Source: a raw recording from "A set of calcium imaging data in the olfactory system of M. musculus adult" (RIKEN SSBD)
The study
In vivo two-photon GCaMP imaging at several stages of the mouse olfactory system, comparing activity during nasal airflow (natural breathing, artificial sniffing or continuous flow) and during odors at several dilutions.

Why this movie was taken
It is one recording of many, in a series with benzaldehyde or valeraldehyde under continuous or periodic airflow, and was not chosen for what it shows. It films mitral/tufted cells in the olfactory bulb of a living mouse (dendrites in glomeruli, inferred). File labels suggest valeraldehyde 1:100 and continuous nasal airflow in place of sniff pulses; the odor itself may be pulsed. GCaMP (variant not recorded) brightens when calcium rises. Both panels show the same 509 x 24 µm strip, 0.66 µm per displayed pixel. Top: gray fluorescence, lightly smoothed. Bottom: dF/F against the mean of 47-52 s, 4 µm blur: black no change, red +30%, yellow +80%, white +150% or more, blue -25%, cyan -50%. There are 207 frames, 0.106 s apart, each the mean of 3 scans, covering 47.0-68.8 s of a 76 s recording. Stimulus times are not recorded; odor onset near 54 s is only inferred from sampled trials of the series. No motion or bleaching correction; detector offset not subtracted.

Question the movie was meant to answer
Does fluorescence in this strip change around the presumed odor time under continuous airflow, and if so where, when and in which direction?

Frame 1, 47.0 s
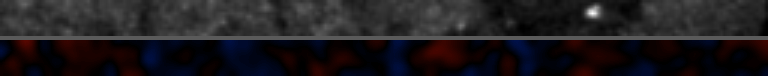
Mitral and tufted cells are the output neurons of the olfactory bulb. Each normally sends one apical dendrite into a single glomerulus, where its tuft receives glutamate from olfactory sensory axons that all express the same receptor. Periglomerular and short-axon cells inhibit both the axon terminals and the tufts, so an odor can raise calcium in some glomeruli and lower it in others. Sensory neurons also respond to the pressure of moving air, and sniffing normally packages their input into bursts. Steady airflow removes that rhythm, so the recording can test how valeraldehyde is represented without sniff timing.

The cells are now in their baseline, probably about 7 s before odor. GCaMP shows broad, finely mottled stretches, as expected of intermingled dendritic tufts, so these are probably glomerular neuropil. A darker gap about 80 µm wide interrupts them. It is probably a weakly labelled glomerulus rather than a mere border or vessel, because in other recordings of this strip it brightens as one sharply bounded unit. A compact bright body within it could be a small soma or a dendrite in cross-section; its brightness alone does not show that it is active. The dF/F map holds only weak, scattered rises and dips, which look like noise or small spontaneous fluctuations, and no glomerulus-sized region is clearly activated or suppressed.

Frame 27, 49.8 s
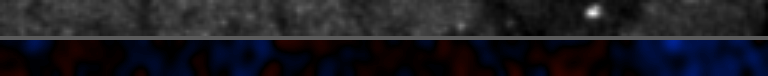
The mitral and tufted cells are still at baseline, but in some glomeruli their resting calcium fluctuates in patches shared by many dendrites. At 48.4-48.5 s the neuropil in the middle of the strip dims together by 7-9% over about 50 µm; by 48.9 s it is about 6% above its mean. The neuropil on either side barely moves. The stretch beyond the dark gap, about 80 µm wide and plausibly one glomerulus, is raised by about 5% at 47.4 s and again at 49.4 s, then falls to roughly 6% below its mean at 49.8 s.

Photon noise alone would not readily dim a whole stretch at once, so my earlier reading of the map as mostly noise may be too simple. Tufts in one glomerulus share sensory input and inhibition, and are electrically coupled, so a brief lull in ongoing drive could lower their calcium together. Focus shifts explain it poorly, since only one patch changes at a time and the compact bright body stays in place. These swings reverse within about a second, so none is a lasting response, and they set the size an odor effect must exceed.

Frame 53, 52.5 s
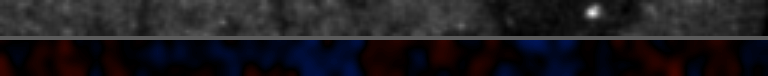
The mitral and tufted cells are still in their pre-odor baseline, and the restless patch is again the 50 µm of tufts beside a thin dark line. Their calcium sinks about 10% at 50.5-50.6 s, rises about 9% above its mean at 51.0 s, reaches about 8% again at 52.1 s and dips slightly by 52.5 s. Neighbouring neuropil stays within about 3%. The dendrites in this patch probably belong to one glomerulus, whose coupled tufts share fluctuating sensory drive and local inhibition. Steady airflow removes imposed sniff bursts but need not make that drive constant, and these swings have no regular period.

Elsewhere the changes are smaller. At 51.1 s the neuropil over roughly the first 180 µm is raised by about 3% while the stretch beyond the dark gap is about 5% low; by 51.6 s that far stretch is about 4% above its mean. Such opposite changes argue against a uniform drift in brightness. No patch holds its change, so there is no odor-like response yet.

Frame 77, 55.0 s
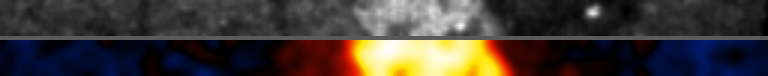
Mitral and tufted cells of one probable glomerulus are now strongly activated, most likely by valeraldehyde. Their dendritic tufts stay within baseline until 54.9 s; at 55.0 s, within a single frame, GCaMP is up about 120% on average and 80-150% from place to place, across some 90-100 µm ending at the dark gap. This dwarfs the earlier swings, and the timing suits odor onset near 54 s plus delivery and transduction delays. Sensory axons sharing a responsive receptor probably release glutamate together here, and synaptic depolarization and spiking open calcium-permeable channels throughout the coupled tufts. A few darker pockets within it respond less, perhaps cell bodies or unlabelled processes.

The adjoining 50 µm patch is up only about 5-10%. It had already risen about 10% on its own at 54.8 s, before its neighbour fired, so spontaneous fluctuation, weak recruitment and scattered light at the shared edge all remain possible. The compact bright body is unchanged, arguing against a focus shift. Elsewhere, including beyond the gap, slight dips stay within baseline range, so inhibition is not established.

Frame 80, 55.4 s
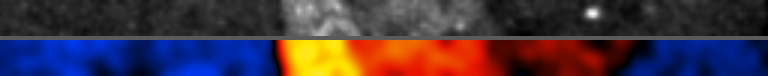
Valeraldehyde now appears to drive two neighbouring glomeruli in sequence. In the first, the mitral/tufted tufts peak at 55.1 s, at about 130% on average and above 150% in the middle, then fall to about 40% by 55.4 s. So fast a fall means calcium entry dropped sharply, either because periglomerular inhibition or depression of axon release truncated the burst, or because the odor supply paused. The adjoining 50 µm patch climbs meanwhile from about 10% to about 75%, peaking some 0.2 s later. That opposite course rules out scattered light as its main source. It is therefore probably a separate glomerulus, with a less sensitive receptor or delayed by inhibition; in other work too, onset latencies of cells around glomeruli spread over about 150 ms and depend on the glomerulus (PMC6397951).

Beyond the thin dark line, tufts across some 180 µm dim progressively to about 15% below baseline. The far stretch dips as deeply by 55.3 s, then begins to recover. These dips exceed any earlier swing in the same places and fit short-axon or periglomerular inhibition lowering tonic calcium. The compact body keeps its place, so a focus shift is unlikely, but the dip must last or recur to be convincing.

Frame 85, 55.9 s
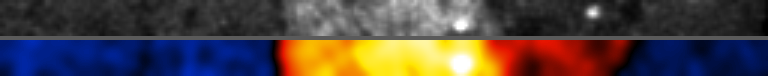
The activated tufts turn out to cycle. In the first glomerulus, calcium returns to baseline by 55.6 s, then climbs to about 70% at 55.7 s and 130% at 55.8 s, about 0.6 s after its first peak. A burst this fully restored argues against lasting synaptic depression, which I had suggested. The drive is probably rhythmic, either from pulsed odor delivery or from local bursts that inhibition ends. Residual breathing-linked airflow alone is less likely, because these tufts showed no such cycle before the odor.

The adjoining glomerulus follows late, bottoming near 15% at 55.7 s and regaining about 60% by 55.9 s. Its lag over two cycles strengthens the case for separate tufts with different input strength or inhibition. A compact structure at the first glomerulus's edge only followed its surroundings in the first burst, falling to about 10% by 55.6 s, but now outdoes them, reaching 130% at 55.7 s and going off scale. It is probably an external tufted cell or a dendrite recruited from the second burst.

The dimmed stretches recover near 55.6 s, the far one to about 10% above baseline, and sink again one or two frames after the burst returns. This fits recurring lateral inhibition.

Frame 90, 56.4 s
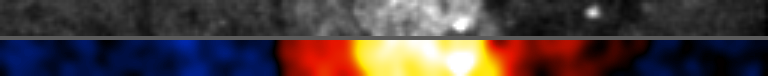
The mitral/tufted tufts fire a third calcium burst, so the odor response is a sustained rhythm of about 1.6 cycles per second. Calcium in the first glomerulus drains to about 25% above baseline by 56.2 s, then jumps to about 120% within one frame at 56.3 s. The adjoining glomerulus lags again: it peaks near 63% at 56.0 s, falls to about 12%, and only starts climbing at 56.4 s. Such regularity suggests a shared periodic drive, most simply pulsed odor delivery, which the second glomerulus reaches later through weaker input or stronger inhibition.

The surrounding tufts overshoot baseline in the trough, the far stretch by about 16% and the distant tufts by about 4%, and dim again at 56.4 s, after the new burst begins. This order fits lateral inhibition followed by release or rebound, though antiphase input could look alike.

The compact structure at the glomerular edge stays near 100% in the trough. It had emptied within half a second after the first burst, so slow clearance alone does not explain this; it probably keeps firing, or loads far more calcium than it can clear before the next burst.

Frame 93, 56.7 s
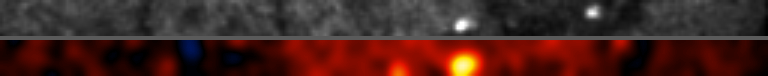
The third burst is ending, and the adjoining glomerulus again fades just behind the first. Calcium in the first falls from about 120% at 56.4 s to about 45% by 56.6 s, while the adjoining tufts rise to a late, smaller peak of about 45% at 56.5 s. Both then drop to 15-20% by 56.7 s, so input or inhibition probably stops entry in both, while pumps clear calcium.

Tufts beyond the thin dark line stay 7-10% below baseline until 56.6 s, then recover to slightly above it by 56.7 s, as does the far stretch. Recovery coincides with the collapse of activity next door, fitting release from lateral inhibition.

The compact edge structure still holds above 100%, and a smaller spot nearby about 45%. Both outlast the surrounding tufts, so probably carry a heavier calcium load, clear it more slowly or keep firing. Within the dark gap, a rise of about 20% peaks at 56.5-56.6 s, after the first glomerulus, so scattered light alone explains it poorly; if the gap is a weakly labelled glomerulus, its own tufts are probably responding late and weakly.

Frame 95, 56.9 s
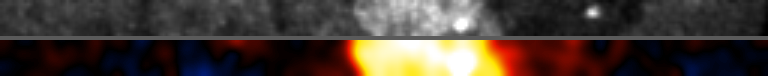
The mitral/tufted tufts of the first glomerulus fire a fourth burst, climbing from about 20% above baseline at 56.7 s to about 55% at 56.8 s and nearly 130% at 56.9 s. The bursts remain about 0.6 s apart and show no clear weakening. That favours a recurring shared drive, although the odor's own timing remains unknown.

The adjoining tufts do the opposite, slipping from about 15% to baseline by 56.8 s and staying near it at 56.9 s. They again miss the start of the burst, as expected if their input is weaker or they are inhibited first.

More distant tufts and the far stretch are still about 9% up at 56.8 s, then sink to baseline at 56.9 s. Following the burst by about one frame suits lateral inhibition, though these changes are small. The compact edge structure adds to calcium left from the last burst, exceeding 150%, so its load builds on what it has not yet cleared.

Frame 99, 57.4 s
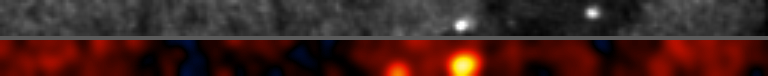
The mitral/tufted tufts complete a fourth burst, and the second glomerulus contributes less each time. Calcium in the first glomerulus is still about 110% above baseline at 57.1 s, then drains over about three frames to about 17% at 57.4 s. The adjoining tufts reach about 20% at 57.1 s, peak near 32% at 57.2 s and return to baseline. Their earlier peaks were about 76%, 63% and 45%, so their receptors may be adapting, their axon terminals depressing, or local inhibition building, while the first glomerulus still fires strongly. In anesthetized mice, glomerular habituation to a 30-s odor was traced to sensory-neuron adaptation rather than synaptic rundown (PMC4585128), which makes the first of these plausible.

Distant tufts and the far stretch sink 6-9% at 57.1-57.2 s, then rise 7-14% by 57.4 s, again fitting lateral inhibition followed by release. The adjoining tufts rise while this dimming is deepest, so sharing that inhibition poorly explains their lag; later or weaker excitation now seems likelier.

The compact edge structure keeps about 100% and the smaller spot about 45%, again outlasting the surrounding tufts.

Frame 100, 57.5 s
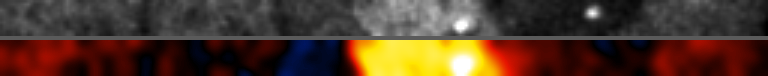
The mitral/tufted tufts of the first glomerulus launch a fifth burst, rising from about 17% above baseline to about 90% within one frame, some 0.6 s after the fourth began. The whole width of some 90 µm rises together, as expected if tufts share synchronous axon input and electrical coupling. The size of the jump shows that neither sensory input nor the tufts have run down much.

The adjoining tufts slip about 4% below baseline as this burst begins, while more distant tufts and the far stretch are still about 7-10% up. The dip is small and looks like the tail of their own decline from 32% through 17% and zero: because they trail the first glomerulus by about 0.2 s, their lowest point falls at the start of its next burst. Short-range inhibition could deepen it, but the burst need not cause it. Each of their troughs is lower than the last, so suppression is building as their peaks shrink.

The compact edge structure adds to its leftover calcium again, exceeding 150%.

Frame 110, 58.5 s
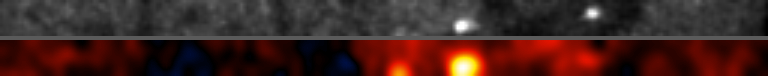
The mitral/tufted tufts of the first glomerulus complete a fifth and a sixth burst, still without clear weakening. Their calcium falls from nearly 100% above baseline at 57.7 s to 25% at 58.0 s, returns to about 115% at 58.1-58.2 s, then drops to about 20% by 58.5 s. The adjoining tufts again peak late and smaller, at about 25% and then 16%, so their decline continues, probably through adaptation or growing inhibition.

Those tufts sink to about 3-6% below baseline at 58.0-58.1 s, starting while the first glomerulus is still quiet. So the next burst does not trigger the dip; a lull in their own input or lingering inhibition fits better. Distant tufts and the far stretch still sink 5-9% during bursts and rise 10-13% between them.

Within the dark gap, calcium hovers around 10-20%, rising slightly after each burst and falling little between, as if its tufts respond weakly and clear slowly. The compact bright body there shows no burst-locked change.

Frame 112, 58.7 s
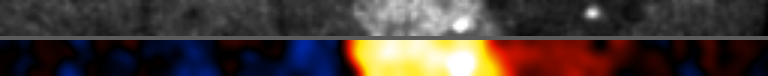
The mitral/tufted tufts of the first glomerulus fire a seventh burst: calcium climbs from about 20% above baseline to about 53% at 58.6 s and 120% at 58.7 s. The cycle remains 0.6 s long and the burst is not weaker, so neither the axon terminals nor the tufts have run down much.

The adjoining tufts fall from baseline to about 8-9% below it at 58.6-58.7 s, as this burst begins, their deepest trough so far. Distant tufts are still about 7% up at 58.6 s and sink to baseline only one frame later. The dip fills the adjoining patch up to the thin dark line, which again points to a separate glomerulus. It continues the fall that followed their own peak, so it needs no burst next door, although short-range inhibition could add to it. Their troughs keep deepening while the first glomerulus fires steadily, as expected if suppression or adaptation is building in this glomerulus alone.

The dark gap keeps about 13-16%, while the compact body there shows no burst-locked change.

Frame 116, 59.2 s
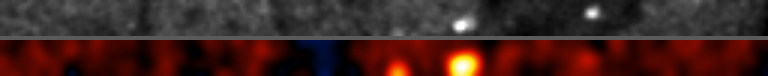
The mitral/tufted tufts of the first glomerulus end their seventh burst, with calcium falling from about 105% above baseline at 58.9 s to 67%, 36% and 15% over the next three frames. Roughly halving each frame is what clearance would produce once entry stops.

The adjoining tufts climb from their dip to about 20% at 59.0 s, then slip back to baseline by 59.2 s. This peak matches or slightly exceeds the last one, so their decline has probably levelled off rather than continuing as I said at 58.5 s. They are already falling before any eighth burst, which favours a lull in their own cycle or inhibition following their own activity.

Distant tufts and the far stretch sink 6-8% at 58.9-59.0 s, then rise 7-10% by 59.2 s. The strip therefore holds three phases, hard to explain by uniform movement. The compact edge structure still holds well above 100%.

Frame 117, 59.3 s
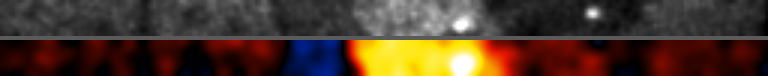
The mitral/tufted tufts of the first glomerulus fire an eighth burst. Their calcium jumps from about 15% above baseline to nearly 90% within one frame, about 0.6 s after the seventh burst began. The tufts again rise together across the full 90 µm, so synchronous axon input and coupling still recruit the whole glomerulus about 4 s into the response.

The adjoining tufts move the opposite way. Their calcium, near baseline at 59.2 s, is now about 8% below it across the patch, right up to the edge of the firing glomerulus. The fall began before the burst and reaches its floor as the burst starts, the same relation as in the last cycles, so a lull in their own delayed cycle can explain it; short-range inhibition from periglomerular or short-axon cells may add to it. So sharp a border between opposite signals also fits two separate glomeruli.

Distant tufts and the far stretch remain slightly raised, by 5-8%, and have not yet dimmed. The compact edge structure again exceeds 150%, adding to calcium left from the seventh burst.

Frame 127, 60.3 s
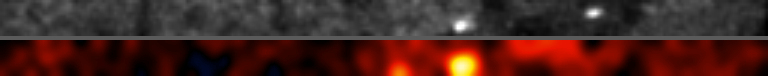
The mitral/tufted tufts of the first glomerulus finish their eighth burst and fire a ninth that is hardly weaker, so their rhythmic drive persists about 5 s into the response. Calcium falls from about 95% above baseline at 59.5 s to 25-30% at 59.7-59.8 s, returns to about 115% at 59.9-60.0 s, then drops to about 20% by 60.3 s.

The adjoining tufts again peak late, at about 20% both times. Between those peaks they sink 7% below baseline at 59.8 s, when the first glomerulus is quiet, and reach their floor of about 9% at 59.9 s, in the very frame where the ninth burst appears. Starting before the burst, the fall favours a lull in their own cycle, or inhibition outlasting their own activity; at its bottom, short-range inhibition from the new burst could contribute.

Distant tufts and the far stretch still dim 7-8% during both bursts and recover between them. Calcium in the dark gap reaches 20-23% just after each burst and still holds about 20% as the first glomerulus fades, supporting a delayed response and slow clearance there.

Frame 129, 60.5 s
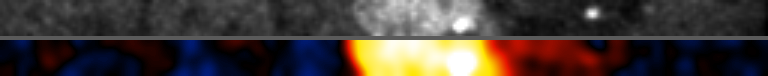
The mitral/tufted tufts of the first glomerulus fire a tenth burst, about 0.6 s after the ninth began. Calcium climbs from about 20% above baseline to 54% at 60.4 s and 123% at 60.5 s, so about 6 s after presumed odor onset neither axon release nor tuft excitability has clearly run down.

The adjoining tufts drop from about baseline to 6-7% below it as this burst starts, as in the previous cycles. Their floor keeps a fixed place in the rhythm, just before their own delayed rise, so it again looks like part of their own cycle; inhibition triggered by the burst may add to it but is not needed. Distant tufts stay about 7% up at 60.4 s, then sink to baseline along with the far stretch, again a frame later.

Calcium in the dark gap declines from about 21% to 13% while the first glomerulus brightens. That opposite course argues against scattered light and suggests delayed activity as well as slow clearance there, as expected of a third, weakly driven glomerulus.

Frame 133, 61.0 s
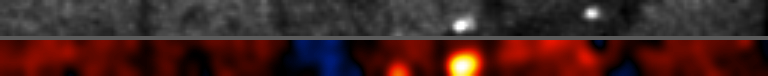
The mitral/tufted tufts of the first glomerulus complete their tenth burst and return almost to baseline. GCaMP is near 105% at 60.7 s, then falls to about 67%, 36% and 12% by 61.0 s. The first two steps fit clearance after calcium entry stops. The last is steeper than simple halving, so inhibition below resting drive may add to it.

The adjoining tufts rise out of their dip as the first glomerulus fades, peak late at only about 15% at 60.8 s, then sink to about 4% below baseline by 61.0 s. This decline begins with no eleventh burst under way, so burst-triggered inhibition cannot fully explain it; a trough in their own drive or inhibition after their own activity fits better.

Distant tufts and the far stretch stay 3-7% low until 60.8 s, then rise about 10% by 61.0 s, again suggesting release from lateral inhibition. The compact edge structure and the smaller spot again outlast the surrounding tufts.

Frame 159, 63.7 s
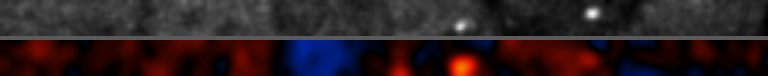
The mitral/tufted tufts of the first glomerulus stop bursting: an eleventh burst would be due near 61.1 s and does not come, probably because the odor ends; failure of the drive is possible. They sit at baseline by 61.2 s, then drift up to about 10% by 61.8 s and relax slowly. The compact edge structure holds about 120-140% until 61.9 s, then falls to about 50% by 63.7 s. Since it does not fall at once, it may keep firing weakly for about a second before clearing slowly; it never steps up as it did with each burst.

The adjoining tufts fall to about 20% below baseline at 61.2 s, then ease to about 15% below at 62 s and 10% below by 63.7 s. This extends the troughs that deepened during the bursts, and sustained suppression without bursts next door shows that ongoing bursts are not needed to maintain it. Slow GABAergic inhibition, or adapted sensory axons losing tonic airflow drive, could explain it. The more strongly activated first glomerulus lacks such a trough, so prior activity alone is a poor explanation.

Distant tufts stay 10-13% up until about 62 s, then relax to about 5% by 62.8 s, fitting rebound from lateral inhibition.

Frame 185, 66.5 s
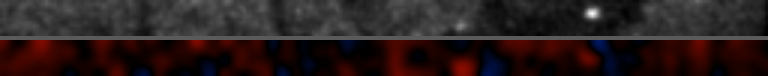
The adjoining tufts are emerging from their suppression, about 4 s after the bursting stopped. Their calcium stays about 7-13% below baseline until 64.8 s, is about 5% below at 65.0 s and touches baseline at 65.2-65.5 s. A dip to about 5% below at 66.0 s is no larger than the spontaneous swings this patch showed before odor, and it is back at baseline by 66.5 s. So gradual a return fits fading GABAergic inhibition, or sensory axons regaining tonic airflow drive. The frames cannot separate these.

The first glomerulus stays about 5-10% above its mean with no new burst, so its response has ended. Distant tufts also keep a residual 5%. The compact edge structure declines smoothly from about 50% to about 20%, roughly halving every 2 s, as expected if it is strongly buffered and clearing calcium without renewed entry.

In the dark gap, the leftover rise fades from about 10% into small fluctuations. The paired rise and dip flanking the compact body reflects a displacement of about 1 µm rather than activity.

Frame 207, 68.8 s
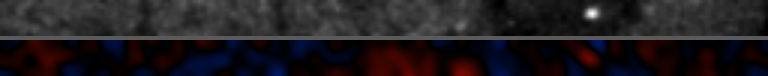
The mitral/tufted tufts have settled back into resting fluctuations, with no rebound burst about 8 s after the rhythm stopped. The adjoining tufts hover around baseline, within about 5%, until 68.3 s, then dip about 10% at 68.6 s and return by 68.8 s. That is a brief swing of the size they made before odor, so their post-odor suppression has lifted and their spontaneous fluctuation has resumed. The far stretch stays within about 4% of its mean. The first glomerulus is only about 5% up at 68.8 s, too little to call a new response, and distant tufts have lost their small residual rise.

The compact edge structure drifts down from about 20% to about 10%, with small fluctuations. It is still slowly clearing calcium, some 8 s after the last burst, though a slight tissue displacement could leave an offset. The rise and dip flanking the compact body in the gap persist in every frame, supporting a small lasting displacement.

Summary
Mitral and tufted cells collect receptor-specific sensory input in glomerular tufts, where local interneurons can inhibit them. Until 54.9 s their calcium made only brief, patchy swings, up to about 10% in one restless 50 µm patch and smaller elsewhere. At 55.0 s, tufts across about 90 µm, probably one glomerulus, rose about 120% within one frame. They then fired ten bursts, 0.6 s apart, with little weakening until 61.0 s. Synchronous axon input and tuft coupling probably recruited them together.

The adjoining 50 µm patch, probably another glomerulus, followed about 0.2 s late in each cycle. Its peaks shrank from about 76% (55.4 s) to 15-20% from 58.3 s on, and its troughs sank from 15% above baseline to 6-9% below. More distant tufts dimmed about 15% with the first burst and 7-11% with later ones, and recovered between them; the far stretch did much the same. This fits lateral inhibition.

Bursting stopped near 61 s. The first glomerulus returned close to baseline, while its neighbour fell to 20% below at 61.2 s, was still about 10% below at 64.7 s and reached baseline by 65.5 s. No burst returned by 68.8 s.

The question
Yes, fluorescence changes around the presumed odor time. It rises at 55.0 s in the 90 µm glomerulus, then in its neighbour by 55.4 s (55.9, 57.5 and 60.5 s show the pattern). The dark gap, probably a weakly labelled glomerulus, gains only about 20%. Decreases are smaller: distant tufts and the far stretch with each burst, and the neighbour between its later peaks and after 61 s.

The movie answers where, when and in which direction clearly for the rises. The distant dips are also reliable, since resting swings there were within about 3% and the dips recur in every cycle; in the far stretch only the first clearly exceeds its resting swings. The tissue shifts by about 1 µm over the response but not in time with the bursts. A second recording under the same labels repeats the pattern, starting about 0.5 s earlier. Without stimulus times, linking the response to valeraldehyde remains an inference, and odor pulsing is unverified. Because detector offset remains, percentages are approximate.

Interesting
1. The response is rhythmic, at about 1.65 bursts per second, despite continuous airflow. These tufts show no such rhythm before or after the odor, whereas under the periodic airflow of a companion recording they cycle throughout. Mislabelled airflow or residual sniffing is therefore unlikely. The 0.6 s period matches the series' artificial sniffs and the ten bursts recur between trials, so pulsed odor delivery is the likeliest source, though local circuitry is not excluded. Record odor concentration at the nose, then give one long, unpulsed odor step under the same flow.

2. The adjoining tufts lag and weaken, then stay suppressed while the first glomerulus does not. This could reflect a less sensitive, adapting receptor or slow inhibition. I am confident of the pattern, which the second recording repeats, but not of the mechanism. Vary concentration, image axon terminals and tufts together, and apply GABA-receptor blockers locally.

3. The compact structure at the first glomerulus's edge empties with its surroundings after the first burst, but from the second it exceeds 150% and holds about 100% or more between bursts. After the last burst it stays at 120-140% for about a second, then halves roughly every 2 s. Its late recruitment argues against slow clearance as the only cause; prolonged firing or a heavier calcium load may contribute. It may be an external tufted cell or dendrite, but its identity is a guess. Trace it in a z-stack and record its spikes during imaging.

